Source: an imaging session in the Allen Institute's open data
# Somatostatin cells that follow the picture, and a few that follow the mouse when the screen is blank

Three inhibitory neurons in the lateral visual area of this mouse burst together almost every time its eye jumped. They did so in front of a blank grey screen, while most of their neighbours were silent. If a picture was on the screen when the eye moved, the burst was held back until the picture had gone. During a film it almost disappeared.

Most of the other somatostatin (Sst) cells behaved the opposite way. They did little on grey, preferred one or two still images, and reached peaks five to six times higher in the continuous film. One genetic label therefore covered at least two kinds of activity. A large population reported what was on the screen, and a handful of cells tracked the animal's own movements when the screen was empty. All measurements here come from one session in one mouse.

## The circuit and the experiment

Sst cells are known to inhibit mainly the dendrites of pyramidal neurons. They pool excitation from nearby pyramidal cells, through synapses that strengthen during sustained firing. They inhibit, and are inhibited by, a second class of interneuron, the VIP cells. This wiring suits them to measuring how busy the local cortex is and restraining it in proportion.

Two-photon imaging followed 92 labelled cells in a four-month-old male mouse, about 11 times a second. Of these, 56 lay in primary visual cortex (V1), at four nominal depths from 75 to 350 µm. The other 36 lay in the neighbouring lateral area (LM), at three depths from 65 to 275 µm. Activity is given as ΔF/F, the percentage by which the calcium indicator GCaMP6f brightened above rest. Large signals probably exaggerate differences in spike rate.

The mouse had been trained to lick for water when a repeatedly flashed photograph changed. Each flash lasted 0.25 s and was followed by 0.5 s of grey, and occasionally a flash was omitted. On this day all eight photographs were new to it. Five minutes of grey screen came before and after the hour-long task, and ten passes of a 30-second film ended the session.

The mouse worked for only ten minutes. It caught 33 of the first 46 test changes and none of the remaining 297. It was not drowsy: it ran for 73% of the hour, and its pupil widened by 20%. Its saccades, the quick sideways jumps of the eye, rose from 1.6 a minute while it worked to 12.3 a minute afterwards. Most of what follows thus describes an alert animal that was ignoring its task.

## 1. A film recruits far more Sst activity than the task's images

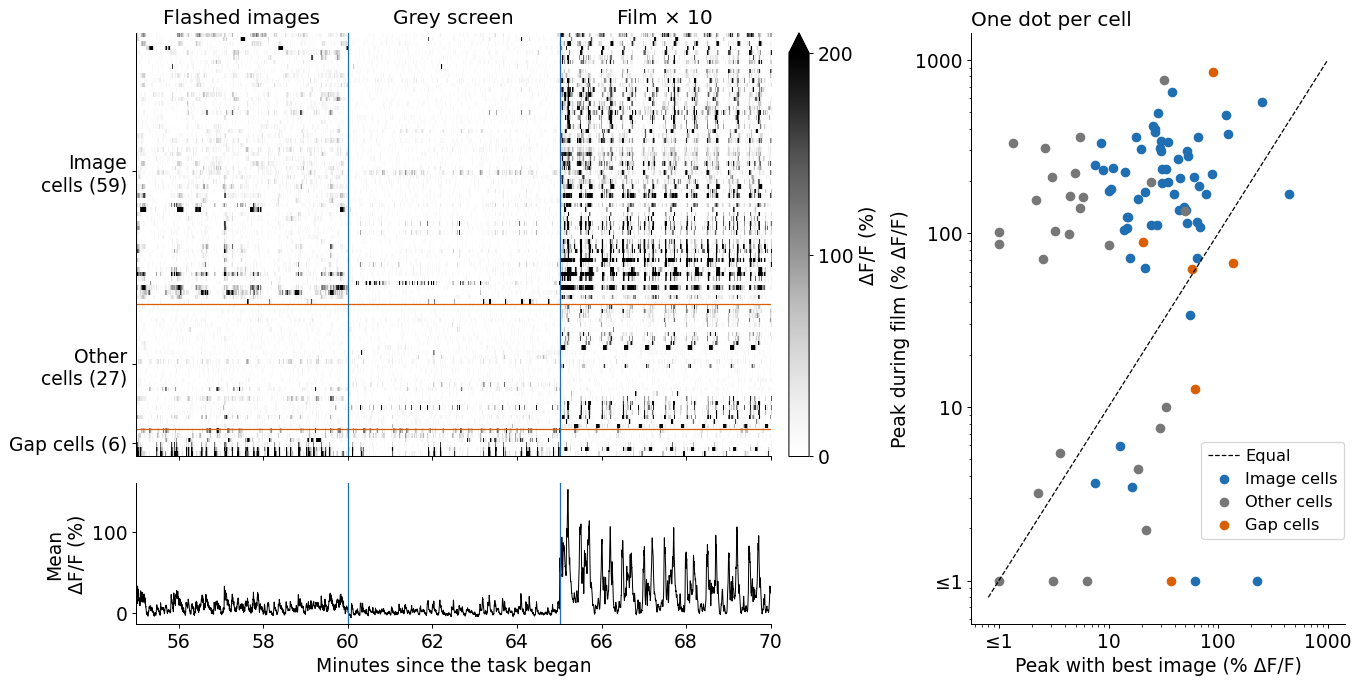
Fifty-nine cells, called image cells here, were clearly excited by at least one photograph. They were selective: 45 of them gave more than half their best response to only one or two of the eight. The whole population's response to a single flash identified the image 92% of the time on held-out trials, where chance is 12.5%. Running raised the responses of image cells by a median of 37%, in line with earlier work on Sst cells and large stimuli (Dipoppa et al., 2018).

These responses used little of the cells' range. The median cell peaked at 26% ΔF/F with its best image and at 163% at its best moment in the film. The film won in 75 of 92 cells. Of the 27 cells that the images neither clearly excited nor consistently suppressed, 18 exceeded 50% in the film. Judged by the task alone, a fifth of the population would have wrongly seemed only weakly visual.

The pattern of the film responses repeated closely, with a median correlation of 0.71 between passes, although mean activity halved, from 56% on the first pass to 28% over the last five. The responses came in shared waves. Of the 75 most reliable cells, 47 peaked within two stretches that together lasted 7 s. Only two peaked in another stretch of 12 s, when the population fell back to its average level in the task.

Arousal does not account for the difference. With the mouse standing still, the median cell averaged 16% during the film and 2% during the task. At similar pupil sizes the values were 19% and 4.5%. Background glow from surrounding axons and dendrites did not explain it either. There were exceptions, however. One LM cell reached 228% with its best image and stayed silent throughout the film.

Much of the difference may lie in the comparison itself. Pictures filled only a third of the task's time, calcium accumulates during sustained firing, and the film offers many more scenes: the best of eight random moments gave about 90% rather than 163%. The strengthening synapse from pyramidal cells could add to this, since a quarter-second flash gives it little time to build. The mouse had probably also seen the film in earlier sessions. Duration, motion, content and familiarity cannot be separated here.

## 2. The blank screen belongs largely to different cells

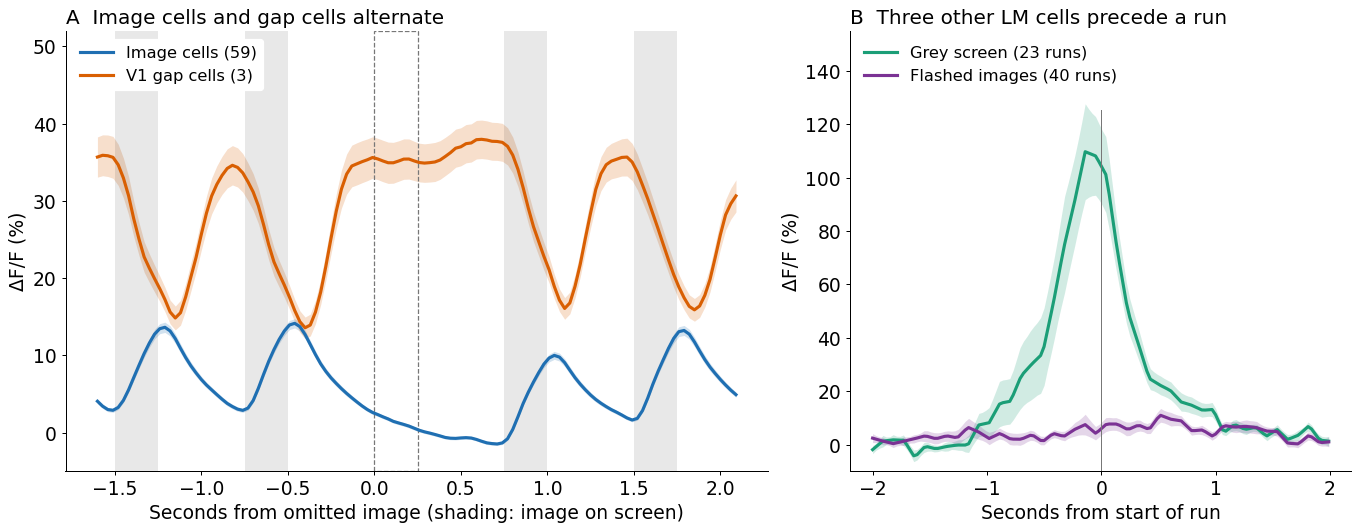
On the grey screen, 78 of the 92 cells averaged less than 5% ΔF/F, although a few image cells were clearly active. What activity remained was not a faint replay of vision. Cells that were more active on grey were, if anything, slightly less active in the film (rank correlation −0.1 to −0.3, depending on the measure of activity). Among the reliable film cells, pairs that shared film responses were no more likely to fluctuate together on grey (r = 0.04).

Six cells, three in each area, supplied nearly half of all the grey-screen signal. They are called gap cells here, because at least seven of the eight images suppressed each of them and they recovered in the gaps between flashes. A flash cut their signal by 52–80%, with the trough about 0.35 s after its onset. Five of the six were also quieter in the film than on the preceding grey screen. Image cells and gap cells therefore took turns through the flash cycle (panel A shows the three in V1).

When a flash was omitted, no image cell responded, and their signal simply decayed. The gap cells stayed high until the next real image pushed them down. Their dip thus requires a picture and is not produced by the expectation of one.

The three gap cells in V1 depended on locomotion. On the final grey screen they averaged 25–58% during running and at most 7% at rest. The simplest reading is that they receive a movement-related drive together with broadly tuned, visually driven inhibition. VIP cells are a plausible source of that inhibition, because in this task they are excited by novel images (Garrett et al., 2020). They were not recorded here.

## 3. Three LM cells burst as the mouse stirs before a run

A separate cluster of three cells, 167 µm deep in LM and within 100 µm of one another, became active just before runs (panel B above). On the final grey screen their activity reached half its peak about 0.4 s before the wheel turned, and it collapsed as the run got under way. Across 23 runs they rose by an average of 87% in the half second before the start. The strongest cell did so clearly in 20 of the 23. The signal was just as large when no saccade accompanied the start.

During the last ten minutes of flashing images, the same cells rose by only 2% before 40 runs. The tissue shifted slightly before runs in both periods, so the bursts are unlikely to be an artefact of brain movement. All three cells also responded strongly to the film, which means that one cell can carry a visual signal in one setting and a movement-related signal in another.

The cells did not lead the body, however. The tissue shift, a sign that the mouse was already moving, reached half its size 0.5 s before the wheel turned. And 10 of 31 bursts led to no run, though most came with the same shift. The cells may therefore follow a change of posture rather than a plan to run. The evidence comes from a single five-minute period, because the mouse hardly stopped running during the first grey screen.

## 4. Three deeper LM cells burst after saccades

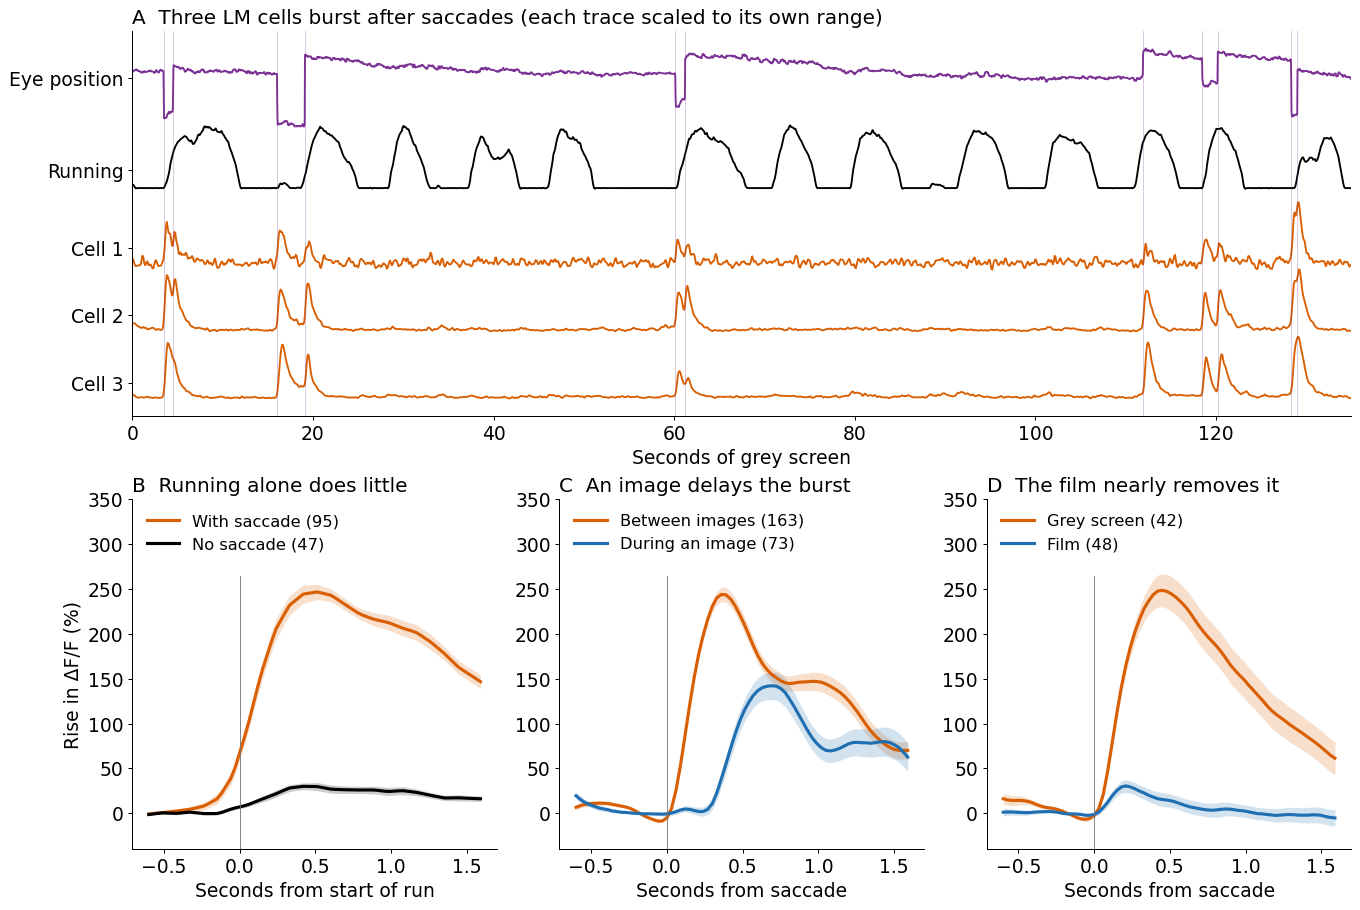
The three gap cells of LM lay 275 µm deep and 45–180 µm apart. On the grey screen their activity began to rise within 0.1 s of a saccade and peaked at about 0.4 s (panel A). The average rise over the first 0.6 s or so was 186%. They produced a burst, meaning a rise above 50%, after 38 of 42 well-separated saccades, compared with 7% of randomly chosen moments. Conversely, 42 of their 53 bursts on grey followed a detected saccade. The response recurred across 536 saccades during the task, where it averaged 121%. Saccades in both directions worked, one about 1.4 times as well as the other when no saccade had come shortly before.

The mouse often moved its eyes as it started to run, but the cells followed the eyes (panel B). They rose by 209% at 95 starts with a saccade and by 24% at 47 starts without one. Saccades in the middle of steady running still gave 104%.

Movement of the brain does not explain the bursts, since the seven other cells in the same field rose by 12% at most. Nor are the three a single cell seen several times. Their correlations were 0.71–0.87 on grey but fell to between −0.07 and 0.52 in the film. Sixteen other cells across V1 and LM had detectable saccade responses on grey, all far smaller.

Mouse V1 is known to receive a non-visual, direction-selective saccade signal from the pulvinar nucleus of the thalamus, and its saccade responses survive silencing of the retina (Miura and Scanziani, 2022). A similar input to LM could drive these cells. However, their bursts followed the eye movement rather than preceding it, and a saccade sweeps the edge of even a blank monitor across the retina. A visual origin remains possible.

## 5. A picture holds the saccade burst back

Saccades fell at all points in the flash cycle, which provided a natural experiment (panel C above). When the eye moved just after an image had gone, the three cells rose by 169% within 0.1–0.3 s. When it moved during the first half of a flash, they rose by 4%. Both values are over and above the cells' usual rhythm with the flashes.

The missing burst then arrived late. It began once the image had disappeared and reached 136% by 0.5–0.7 s after the saccade. The drive to these cells therefore seems to outlast the eye movement by several tenths of a second, and to show itself as soon as the picture stops suppressing them.

The film offers no blank intervals, and there the saccade response shrank to 18%, about a tenth of its size on grey (panel D). Large saccades fared no better. The cells had not faded from view, because one of them reached over 800% at a particular moment in the film. That response also shows that some visual input can excite a gap cell strongly.

The gate could be visually driven inhibition or a loss of excitation. Two observations argue against the neighbouring Sst cells as its source. The best image drove LM's image cells 15 times more strongly than the worst, yet the two suppressed the saccade cells almost equally. And the saccade response remained small (24%, from 15 saccades) in the part of the film where the other Sst cells were least active. The gate appears to respond to almost any pattern on the screen.

## 6. Cells at different depths treat repetition differently

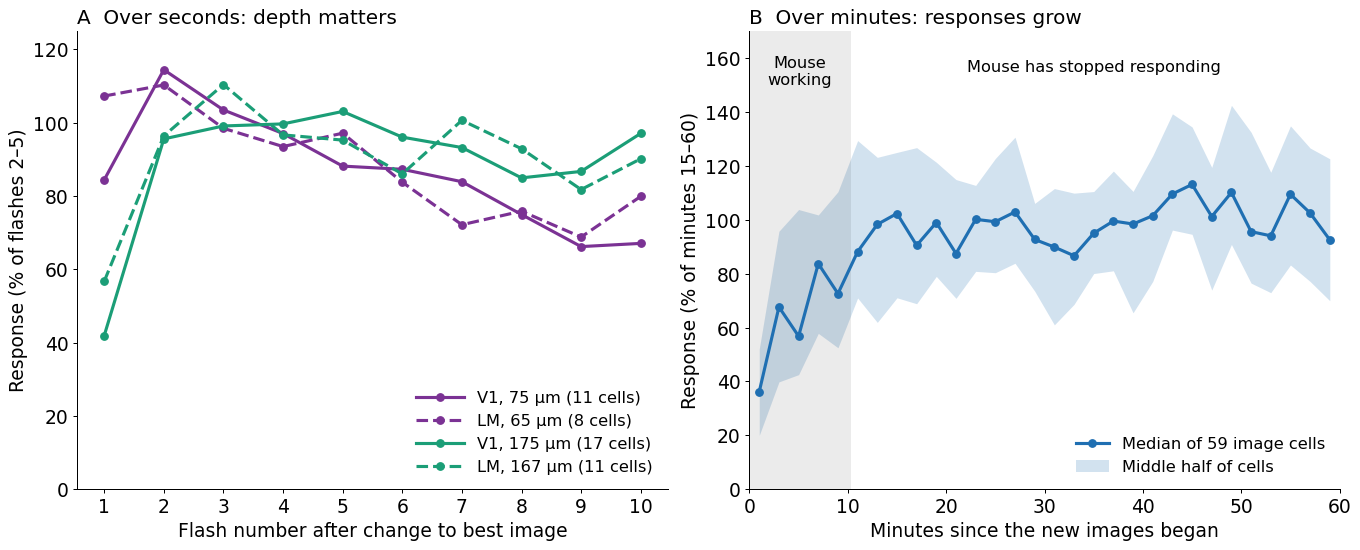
A newly changed image is the event that the mouse had been trained to detect. Image cells about 170 µm deep responded least at exactly that moment (panel A). The first flash of their best image evoked only 56% of the response to flashes two to five (95% interval 46–66%). It was the weaker response in 24 of 28 cells, and the pattern appeared in both V1 (42%) and LM (57%). By the second flash the cells were near full strength. From the tenth flash onward they still gave 103%.

The 19 image cells about 70 µm deep responded almost fully to the first flash (94%) and then tired, falling to 69% from the tenth flash onward. Over a few seconds of repetition, the balance of Sst activity thus moved from the shallower cells to those 100 µm below.

The difference held in both halves of the session, during running alone and in the absence of saccades. Leftover calcium, which can inflate the indicator's next response, is unlikely to explain it all. After an omitted flash had allowed the signal to decay, the returning image still evoked about 82% at both depths. The 12 image cells at 275–350 µm gave no clear answer: their first flash evoked 88% with the best image but about half across all eight. Each depth was also sampled by only one field per area.

Sst cells in V1 are known to include both depressing and sensitizing types (Heintz et al., 2022). This session suggests that the two may be partly sorted by depth. The cells at 170 µm could be driven through synapses that remain strengthened from one flash to the next, or they could be briefly inhibited by VIP cells when the image changes. Either way, their targets would receive less inhibition from them during the first look at a changed scene.

## 7. Responses to the new images grew over the first ten minutes

The image cells also started weakly on a much longer timescale (panel B above). With the mouse running, responses to their best image in the first two minutes were 36% of the level they later held. They were 53% over the first five minutes, 73% over the next five and 94% over the five after that. Fifty-one of the 59 cells began below their later level, and V1 and LM began equally low. Flashes with no licking nearby showed the same growth. Across all eight images the growth was smaller and earlier: 54% in the first two minutes, but already 82% over the first five.

Slow drift of the focus, which noticeably changed the resting brightness of half the cells, contributed but does not explain it. Cells whose brightness stayed stable began at 52%. Even cells that dimmed over the hour began at only 80%, while those that brightened began at 44%.

Sst cells in layer 4 of V1 are known to respond more as a stimulus becomes familiar over days (Hayden et al., 2021). The growth seen here could be the first minutes of that process, taking place over only six or seven runs of flashes of each image. The serious rival is engagement, because the responses levelled off at about the time the mouse gave up. Much of the rise came while it was still earning rewards, which favours a gradual process, but its motivation may have waned gradually too.

## What this suggests about the circuit

In this mouse, most Sst activity was selective for the picture and was greatest during the film. It was weaker in the first minutes of the task and, at 170 µm, when an image had just changed. That partly fits the view of Sst cells as a brake that tightens as stimulation persists, leaving fresh input relatively free to excite pyramidal dendrites. But the shallowest cells tired with repetition, and the film was most effective on its first pass. The pyramidal cells themselves were not observed.

The movement-related cells add something less expected. In three small groups, tied to running, to the stirring before a run and to saccades, the movement signal was strong on a blank screen and reduced or removed by pictures. One guess is that these cells damp the cortical activity that the animal's own movements cause when there is nothing to see, and withdraw when there is. Their identity is uncertain. This mouse line also labels some fast-spiking interneurons, up to about a tenth of labelled cells though only 2–3% in upper V1 (Hu et al., 2013), which could account for some of them. Whatever their type, a recording made only on a blank screen would have been dominated by these few cells and would have said little about the rest.

